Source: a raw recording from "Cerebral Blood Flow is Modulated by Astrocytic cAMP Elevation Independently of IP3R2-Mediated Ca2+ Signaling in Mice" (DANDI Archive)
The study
The authors ask whether raising cAMP in mouse cortical astrocytes, using the blue-light-activated enzyme bPAC, changes vessel diameter, and whether this needs calcium release through the IP3 receptor type 2.

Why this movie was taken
It is one of many recordings, from the comparison group for the bPAC mice; nobody chose it for what it shows, and it may be uneventful. An awake male C57BL/6J mouse, about 10 weeks old, is filmed over somatosensory cortex with a one-photon macroscope (560 nm excitation). A red astrocytic calcium indicator brightens as calcium rises; vessels are dark and single cells are not resolved. Left: fluorescence, fixed contrast. Right: smoothed brightness change from the mean of the first 14 s (mid-grey none, white brighter, black dimmer; -20% to +20%). Blood volume, movement and bleaching also alter brightness; neither motion nor bleaching was corrected. A 1 s blue-light pulse falls at 14.2 to 15.2 s; the even flash then is light leaking into the camera. The clip is an excerpt (raw frames 255-704 of 1600) covering 0 to 89.4 s in 150 frames, 0.6 s apart, each averaging three raw frames. Scale not recorded; the view may be rotated or mirrored.

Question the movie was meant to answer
In a control mouse, does the astrocyte calcium signal change over time or after the blue-light pulse, and if so where and when?

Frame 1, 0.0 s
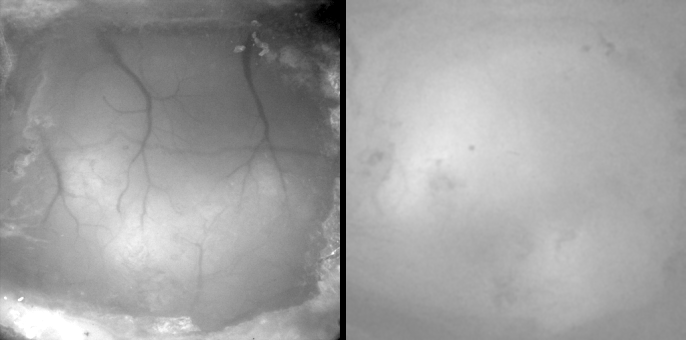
Astrocytes tile the somatosensory cortex here, their fine processes contacting synapses and their endfeet wrapping vessels. In other work, noradrenaline released with arousal or movement drives calcium release from their internal stores, largely through IP3 receptor type 2, often across wide areas together. The indicator reports that calcium as a pooled signal from many cells. Branching surface vessels stand out dark because blood absorbs the light and carries no indicator, and the uneven resting glow probably reflects indicator expression, tissue thickness and illumination as much as calcium.

In bPAC mice, blue light would make cAMP inside astrocytes. As a comparison animal, this mouse shows what the tissue does on its own or in response to the light itself.

The pulse is still 14 s away, yet the cortex is already above its own pre-pulse average. The excess covers nearly the whole window and is strongest in a broad patch on one side and a smaller one diagonally opposite. The astrocytes may therefore be in, or coming down from, a spontaneous calcium rise, perhaps tied to arousal. Bleaching could add a general early excess and lower blood volume could also brighten tissue, but bleaching alone fits the patchiness less well. One frame cannot give the direction of change.

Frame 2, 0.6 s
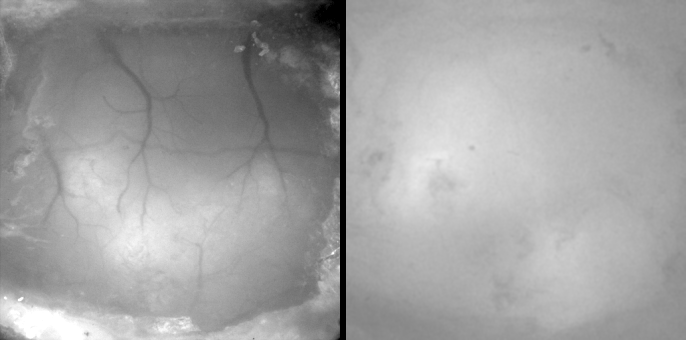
The astrocytes are still above their pre-pulse average, in the same two-patch pattern, so the excess is not noise from a single frame. Persistence over 0.6 s fits astrocyte calcium, which in other work typically rises and falls over seconds as stores release it and pumps take it back up. It would also fit a slow change in blood volume, although the surface vessels show no visible change in calibre.

The smaller patch looks slightly brighter and broader, while the larger one seems a little weaker in places. If that continues, the two regions may be at different phases of a calcium rise, rather than following one uniform decline as simple bleaching would predict. The shift is too small to call an event from two frames, and the direction of the overall signal remains open.

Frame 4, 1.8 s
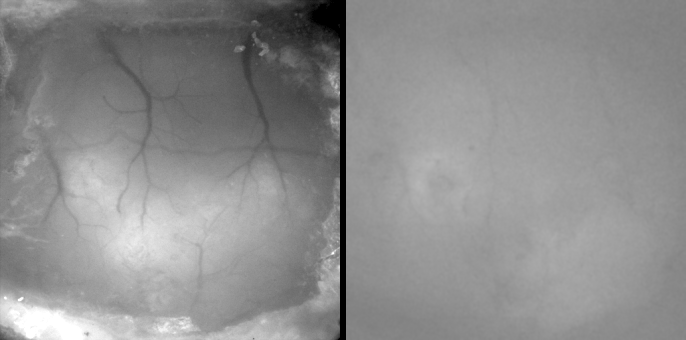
The astrocytes are coming down from a raised state: the excess over the pre-pulse average shrinks at each step and is less than half its earlier size after 1.2 s. Probably a widespread calcium rise, begun before the clip, is ending as pumps return calcium to the stores and out of the cell. Bleaching alone would hardly remove this much so quickly.

The fall covers the whole window and is steepest in the larger patch, leaving a weak ring there and a faint remnant of the smaller one. The smaller patch crested at 0.6 s, when the upper part of the larger one was already slipping, so its astrocytes trail by a fraction of a second and then decline with the rest.

Branches of the surface vessels now show as faint lines darker than the tissue: by 1.8 s both large trees stand out by close to a tenth more of their usual contrast. More blood would do this, and it could contribute to the wider dimming by absorbing light. The cortex hardly shifts here, so a brain movement is an unlikely cause. The vessels do not measurably widen.

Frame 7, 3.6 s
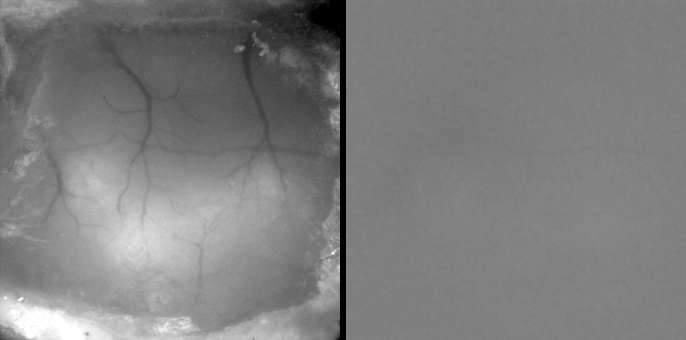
The astrocytes have lost nearly all of the excess. Over 1.8 s the window falls to about its pre-pulse average, quickly at first and then more slowly, as expected when calcium release has stopped and pumps clear what remains. The ring around the larger patch fades by 3.0 s, the smaller patch goes with it, and a weak dimming just below average now appears on the larger patch's side. Because that average includes the bright opening seconds, reaching it does not yet mean resting calcium.

Blood probably shares in the fall. The branching surface vessels darken most clearly at 2.4 s and fade into the tissue by 3.6 s, while the vessel crossing between them is darkest a little later, near 3.0 s. A brief increase in blood that reaches vessels at different times would do this; the cortex barely moves, and no vessel clearly widens. All this precedes the light pulse, so that pulse did not cause it. Whether the rise was spontaneous or followed something before the clip cannot be seen.

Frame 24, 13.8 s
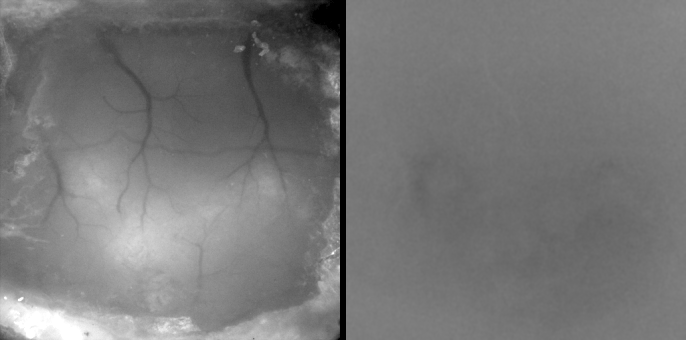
The astrocytes settle into a lower state, and the signal is already turning up again before any blue light arrives. It holds near average until about 6 s, then sinks slowly across most of the window to about 4% below it near 11 to 12 s. By 13.8 s the whole cortex has regained about 1.5%, and the upper cortex about half of what it lost. The level at 3.6 s was therefore a pause in the decline, not its end.

The dimming is deepest where the opening excess was strongest: as a ring around a less-dimmed core in the larger patch, and in a broad zone near the smaller one. This fits the same astrocyte territories dropping from raised calcium toward rest, perhaps as noradrenergic drive wanes. Because the average includes the bright opening, this level is probably close to rest rather than unusually low.

Blood volume rising late could also dim the tissue, but the surface vessels neither darken nor widen. Bleaching may contribute, but the patchiness and recovery argue against it acting alone. The pre-pulse baseline is thus drifting upward just before the light, so a later rise cannot simply be credited to it.

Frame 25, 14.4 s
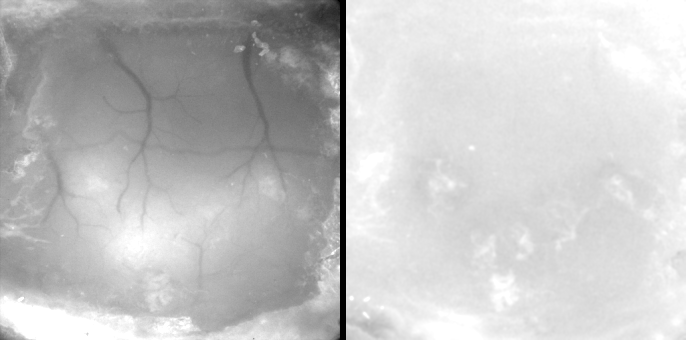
The blue light has now reached the cortex, but this frame cannot show how the astrocytes respond. The whole field jumps from slightly below average to far above it within 0.6 s, including the window margin, where there is little or no exposed cortex. In other work, astrocyte calcium takes longer to build and would not spread so evenly beyond the tissue, so this is pulse light entering the camera. The surface vessels keep their course and show no clear change in calibre.

The brightest spots are patchy material over the cortex and the rough margins, which probably scatter blue light strongly. One such spot lies inside the ring seen dimming before the pulse, so that ring's less-dimmed core may be overlying material diluting the indicator signal rather than astrocytes with different calcium, as my earlier reading implied. Any real response must be judged after the light ends, against a baseline that was already drifting.

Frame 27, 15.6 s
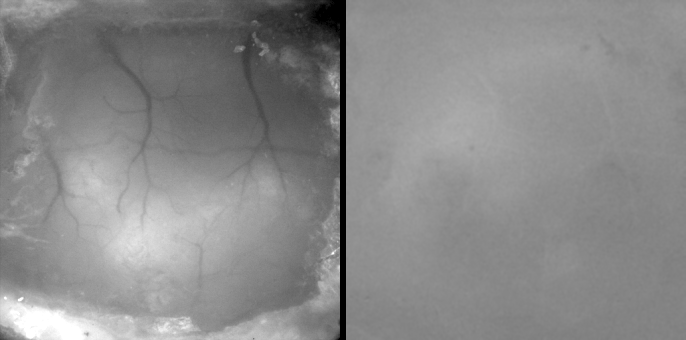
With the blue light off, the astrocytes show at most a modest rise. The even flash has gone by 15.6 s, and the bright scattering spots have vanished with it, confirming that they were pulse light rather than calcium. What remains is a signal slightly above the pre-pulse average over much of the cortex, where it had been slightly below just before the pulse. It is clearest in a diffuse patch beside and below the upper part of one large branching vessel, and weaker around the patchy overlying material.

This unevenness suggests tissue signal rather than leftover leak, and calcium could be starting to rise in those astrocytes. The cause could be arousal from seeing the light, a direct effect of the light, or spontaneous activity continuing the small recovery at 13.8 s. Less blood could also brighten tissue. Faint bright lines along vessels fit slight narrowing or brain movement, but no calibre change is clear. One light-free frame cannot decide.

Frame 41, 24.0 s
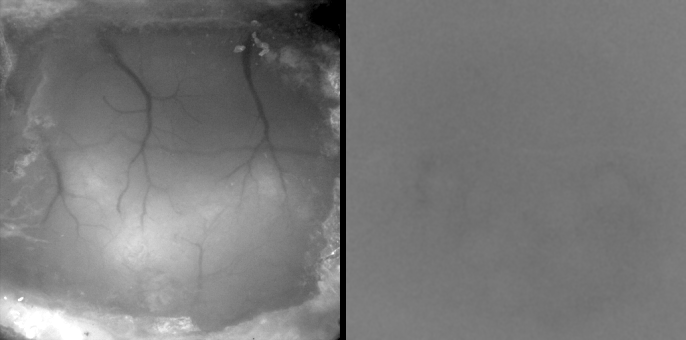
The astrocytes now show a brief, widespread rise, probably of calcium, that is over within about 6 s of the pulse ending. The weak excess at 15.6 s was part of its rising phase: with no blue light on, the signal climbs to a peak at 16.8 to 17.4 s, falls sharply by 18.6 s, and is slightly below average by 21.0 s. A peak 2 to 3 s after light onset fits store release followed by pump clearance. Some red indicators of the R-GECO type are themselves switched brighter by blue light for about a second (PMC3586699), but a patchy signal still climbing 2 s after the light ended is a poor match for that.

The rise is strongest beside the upper part of the large branching vessel. A smaller patch diagonally opposite peaks about a second later, near 18 s, and stands out at 18.6 and 19.8 s as the rest fades.

Blood adds to what follows. The large vessel darkens during the fall, as if filling, then both trees turn into faint bright lines at 22.8 s while the whole window briefly lifts by about 1%; both changes are gone by 24.0 s. Less blood would produce that small late lift. No lasting calibre change is evident. The timing suggests arousal from the light or a direct light effect, but the signal was already turning up before the pulse and the opening excess was high without a pulse in this clip, so coincidence remains possible.

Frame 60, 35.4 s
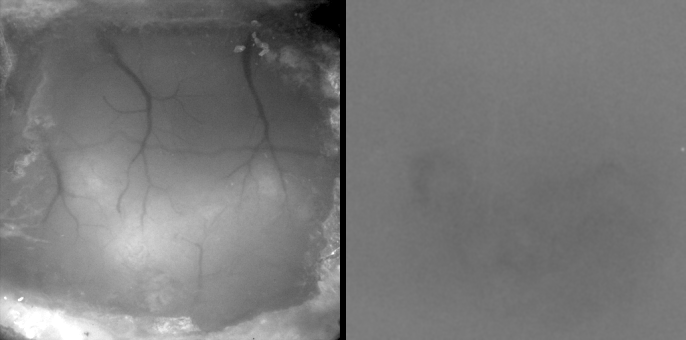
The astrocytes probably sit near rest here: the cortex returns to the low level it held before the pulse rather than entering a new kind of dimming. From slightly below average at 24.0 s, the window drops a few percent by 25.8 s and holds about 4% below average to 30.0 s, almost exactly where it lay near 12 s. The reference average includes the bright opening, which makes this resting level read as negative.

Blood probably shapes the steps around it. Both large vessel trees darken slightly as the cortex drops near 24 to 25 s, but they are back to their usual contrast through the low phase, so the surface vessels give no sign of extra blood sustaining it. As the tissue recovers by 31.8 s, the vessel crossing between the large trees shows as a faint bright line, consistent with blood leaving. The trees darken again near 34 s as the window slips back. No calibre change is clear.

Recovery is uneven: the upper cortex returns nearer to average, while the ring and the broad zone opposite stay dimmer at 35.4 s, which fits resting territories that had opened brightest. Nothing in this phase needs the light as its cause.

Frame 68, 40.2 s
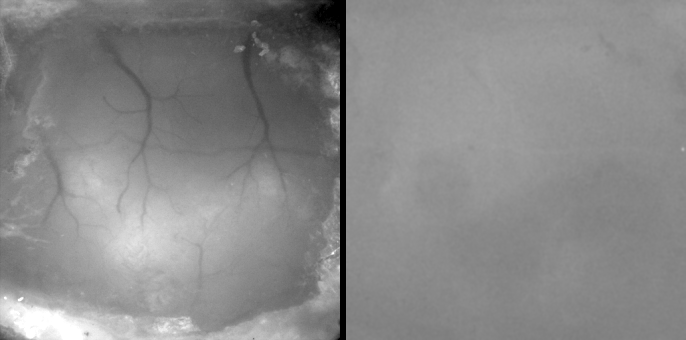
The astrocytes probably begin a new widespread calcium rise, about 25 s after the pulse. The cortex stays a little below its pre-pulse average until 38.4 s, then brightens by several percent by 39.6 s and further by 40.2 s. The upper cortex, around the two large vessel trees, is now clearly above average. The outer side of the ring climbs just as much from a lower start and is about 3% above average, while the broad zone opposite has gained less and is only about 1% above.

Movement comes first. A small sideways shift of the cortex at 37.8 to 38.4 s draws thin paired dark and bright lines along the large vessel, about a second before the main brightening. In other work, astrocyte calcium follows movement and pupil dilation with a short delay, tracking the change in arousal (PMC10089924), and noradrenaline is the likely link, so the order fits an arousal episode. However, the margins brighten as well, so displacement or a focus change may add to the signal, and falling blood volume could contribute without any clear calibre change. The long delay favours spontaneous activity over a light response.

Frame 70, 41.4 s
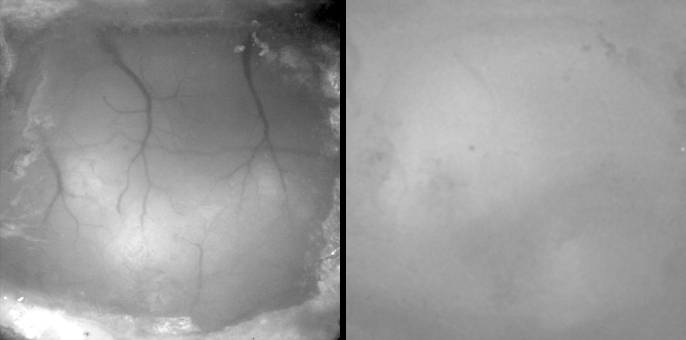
The astrocytes' calcium rise is now well established and still building. The cortex climbs at both steps and reaches roughly a tenth above its pre-pulse average along the large branching vessel on the ring's side. The speed and breadth fit calcium release across many astrocytes at once, probably driven by noradrenaline during arousal.

The tissue around the ring's core has joined the rise, while the overlying material at the core and cortical edge brightens less and stands out darker. The margins also lag behind. That contrast weakens my concern about movement or focus, because the increase follows indicator-bearing tissue, although slight vessel edge lines suggest some displacement.

Opposite, the smaller patch lifts above its surroundings while an oblique band between the two regions trails, so the response is widespread but uneven. Falling blood volume could add to it, but neither large vessel clearly narrows. The peak has not been shown yet.

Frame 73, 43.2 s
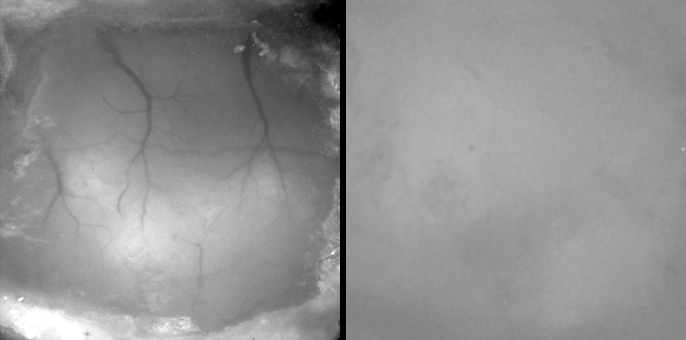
The astrocytes' calcium rise has peaked and is already reversing. The upper cortex beside the large branching vessel stays near its maximum through 42.0 s, slips at 42.6 s and by 43.2 s has lost roughly a third of its excess, about 4 s after the climb began. Pumps clearing calcium once release slows would give this fall.

The smaller patch opposite behaves differently: it keeps lifting slightly to about 42.6 s, roughly a second after the upper cortex reached its maximum, then loses less, so by 43.2 s it stands out as a broad territory beyond the still-trailing oblique band. It also trailed the rest after the pulse, so these astrocytes probably release calcium a little later or clear it more slowly, whether or not light came first.

Blood may hasten the decline. Faint dark lines appear along the large vessel and its lower branches from 42.0 s, as more blood or slight dilation after arousal would produce, but small movement could contribute too, and no calibre change is clear.

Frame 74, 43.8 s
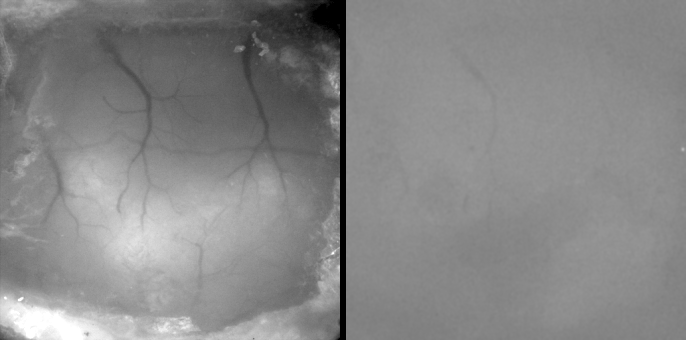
The astrocytes' signal keeps falling fast, and blood now probably contributes more visibly. The upper cortex loses roughly half of its remaining excess in 0.6 s, leaving it only a few percent above the pre-pulse average. The smaller patch opposite falls too, but still stands above the oblique band, so its slower decay is a lag rather than a sustained response.

The large branching vessel now shows as a continuous dark line along its trunk and into its lower branches, with a fainter one on the small vessel near the ring. No bright partner line runs alongside, as a sideways shift would usually leave, so slight dilation or more blood is favoured, though no calibre change is clear in the fluorescence. Similar lines accompanied the opening decline, suggesting that vessels fill as the calcium rise ends. The dimming therefore probably mixes calcium clearance with absorption by blood, and its speed should not be read as clearance alone.

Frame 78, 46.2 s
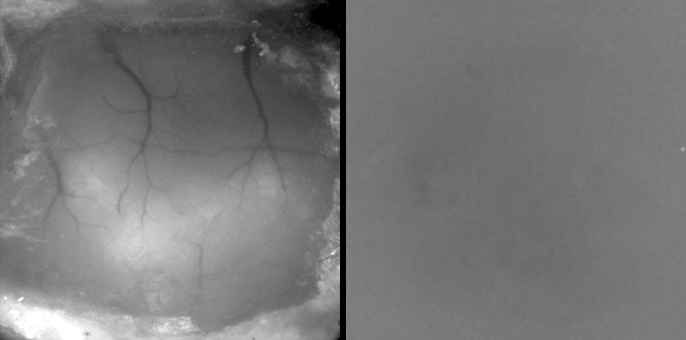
The astrocytes' calcium rise is over, and the cortex passes below its pre-pulse average toward the low level it held earlier. The signal reaches about average at 44.4 s, then sinks more slowly to a few percent below it by 46.2 s. That slowing fits pumps clearing the remaining calcium, with absorption by blood probably deepening the early part of the fall. The smaller patch opposite reaches average only about half a second after the upper cortex, so its lag is short. Tissue on the outer side of the ring becomes the darkest spot from 45.6 s, as in earlier dim phases.

The dark vessel lines fade by about 45 s, apart from a short stretch of the upper trunk. Surface vessels may be returning toward baseline, or the surrounding tissue may simply have dimmed to match as blood fills smaller vessels; no calibre change is clear. Sinking below average is not necessarily a true undershoot, because the average includes the bright opening; the cortex also settled below it before and after the pulse, so this does not require blue light.

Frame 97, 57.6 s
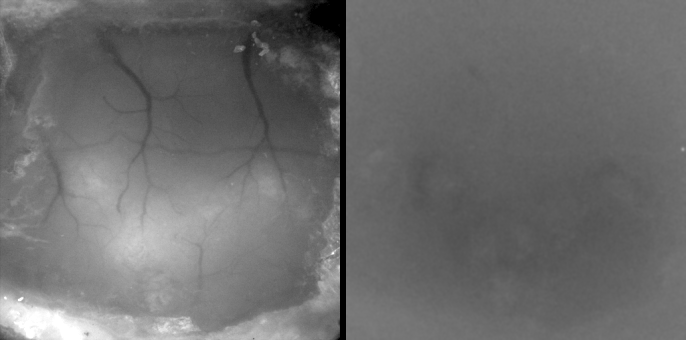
The astrocytes probably return to rest here, with the cortex falling to much the same low level as before. The signal holds a few percent below its pre-pulse average to 48.0 s, drops by 49.8 s and is lowest near 51.6 s, about 5% below average across most of the window, while the margins dim less. That is only about 1 to 2% below the lows near 12 and 27 s, which bleaching could largely account for: in an anaesthetised recording of this mouse the glow fell by about 3% in 90 s without any calcium rises.

The second step comes several seconds after the calcium rise ended, later than simple pump clearance would suggest. A brief increase in blood could add to it, but the surface vessels support this only weakly: one large tree darkens slightly, the other does not.

The upper cortex then partly recovers. Faint bright vessel lines at 55.8 s, gone by 57.6 s, fit blood leaving or slight movement; no calibre change is clear. The outer ring and the lower zone stay dimmer, as in the previous recovery, through bleaching of the brightest tissue, calcium below its raised opening level, or both.

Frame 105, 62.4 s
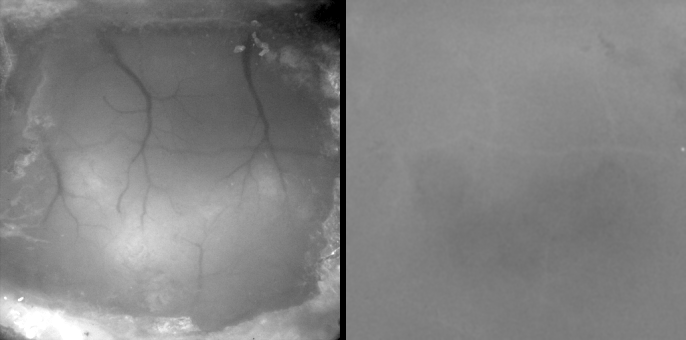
The astrocytes are probably entering another widespread calcium rise, about 47 s after the pulse. The cortex stays a few percent below its pre-pulse average until 60.6 s, then brightens by 61.8 s, and at 62.4 s the upper cortex is about 2% above it. The lower zone and the area around the ring rise too, but reach only about average or just below, as they lagged at the 40 s onset. The ring merges with its core into one dim patch, which fits indicator-bearing tissue brightening while the overlying material at the core lags.

A small shift of the whole cortex at 61.2 s coincides with the first brightening, as body movement during arousal would produce. Blood leaving probably contributes as well: bright lines appear on the crossing vessel and parts of both large vessels, outlasting the peak of the shift, as less blood or slight narrowing would produce, although no calibre change is clear. The dark marks on the overlying material are not extra evidence of movement, since they appear whenever the surrounding tissue brightens. Coming so late without another pulse, this rise looks spontaneous, perhaps another arousal episode, though calcium's share is still uncertain.

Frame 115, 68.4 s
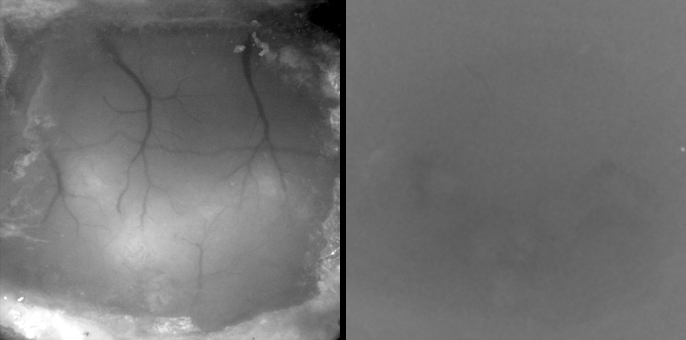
The astrocytes complete another brief calcium rise, weaker than the one near 42 s. The upper cortex beside the large branching vessel on the ring's side reaches about 6% above its pre-pulse average by 63.6 to 64.8 s, slips by 65.4 s, drops sharply by 66.6 s and is a few percent below average at 68.4 s. The smaller patch opposite is late to brighten, being only faintly visible at 64.2 s, and is clearer near 65 s, so it trails by roughly half a second, less than it did after the pulse.

Movement was brief. The cortex had shifted when the brightening began near 61 s but is almost still by the peak, so displacement does not sustain the rise. The dark marks on the overlying material last through it only because that material brightens less than the tissue around it. A dark stretch on the upper vessel trunk appears during the fall, with both large trees slightly darker at 65.4 to 67.2 s, suggesting more blood there, although no vessel clearly widens. As the signal sinks, the ring separates from its core again.

Peaks near 17, 42 and 64 s suggest recurring activity, which weakens the case that the light caused the first.

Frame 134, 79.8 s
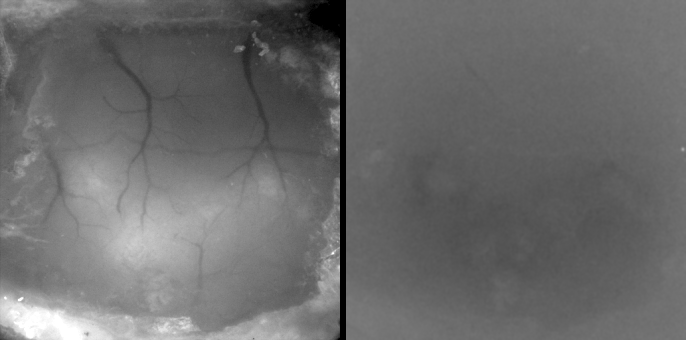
The astrocytes stay in a low state, with no new widespread calcium rise. The cortex finishes its fall by about 69.6 s and then stays 4 to 5% below its pre-pulse average through 76.2 s. This is no deeper than the low near 52 s, and the surface vessels keep about their usual contrast, so it reads as resting level rather than a fresh dip caused by blood.

Two small lifts of about 1%, near 70.8 s and 78.0 s, cover the upper and lower cortex and the ring alike and are each lost within about 2 s. Bright vessel lines accompany the lift at 78.0 s and are gone by 79.8 s. A brief fall in blood volume would brighten the tissue and lighten the vessels together in this way, so these lifts are more likely hemodynamic than calcium. No calibre change is clear.

The slow background loss differs between regions. Since the low near 12 s the lower zone has dropped by about 2 to 3%, while the upper cortex has hardly changed. Much of the lower zone overlaps the brightest resting fluorescence, where stronger illumination could bleach the indicator faster, so cumulative bleaching is the likelier cause, although calcium remaining below its opening level could contribute. This regional loss is not evidence of a delayed light response.

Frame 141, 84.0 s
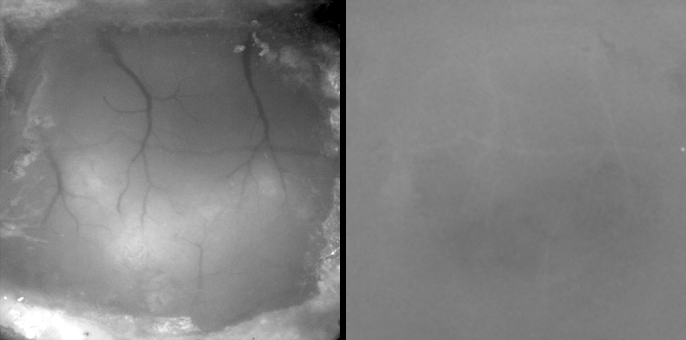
The astrocytes are probably starting another widespread calcium rise, almost 70 s after the pulse. The cortex stays low through 81.6 s, lifts slightly by 82.8 s, then brightens faster at 83.4 and 84.0 s, until the upper cortex is slightly above its pre-pulse average. The lower zone rises too but remains a percent or two below, and the ring again merges with its core, as at the 40 and 62 s onsets.

Blood may begin to leave first: the small vessel beside the ring shows as a bright line from 81.0 s, before the main brightening, and the crossing vessel and parts of the large trees follow by 84.0 s. Less blood or slight narrowing would do this. Movement is a weaker explanation this time, because the cortex shifts only slightly at 82.8 s and lies almost still while the signal climbs; the dark marks on the overlying material show only that it brightens less than the tissue. No calibre change is clear, so blood could supply part of the brightening.

Coming roughly 20 s after the last onset, this supports recurring spontaneous activity, probably linked to arousal, over a lasting light response. Its peak has not yet been seen.

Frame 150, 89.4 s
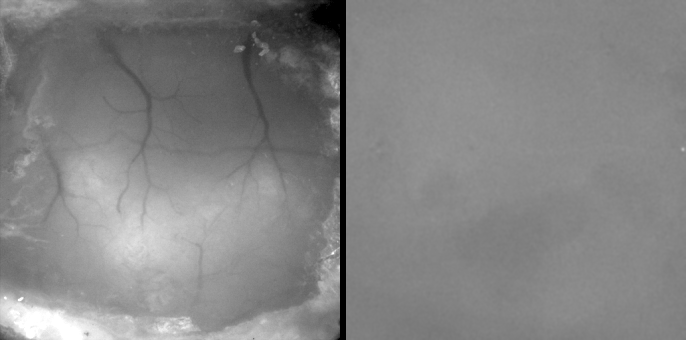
The astrocytes complete a fourth brief, widespread rise after the pulse, again probably calcium. The upper cortex beside the large branching vessel on the ring's side climbs to about 6% above its pre-pulse average by 86.4 to 87.6 s, lower than near 42 s, then is falling by 88.8 s and is 2 to 3% above average at 89.4 s. The oblique band stays darkest at the end. The smaller patch opposite ends up only about 3% above average, but it started from a low level, so it gains about 8%, not much less than the upper cortex.

The crossing vessel's bright line is clearest at 85.2 s and fades as the signal peaks, so blood leaving could have helped the onset. At that same moment the cortex shifts briefly and the large trunk darkens, so movement distorts that frame; it came after the climb began and was largely over by the peak. No calibre change is clear.

Peaks near 17, 42, 64 and 87 s, plus the high opening, suggest recurring activity, here at intervals of about 23 to 25 s, probably with arousal. The light may have timed the first rise, but one pulse cannot show that, and no lasting light response is evident.

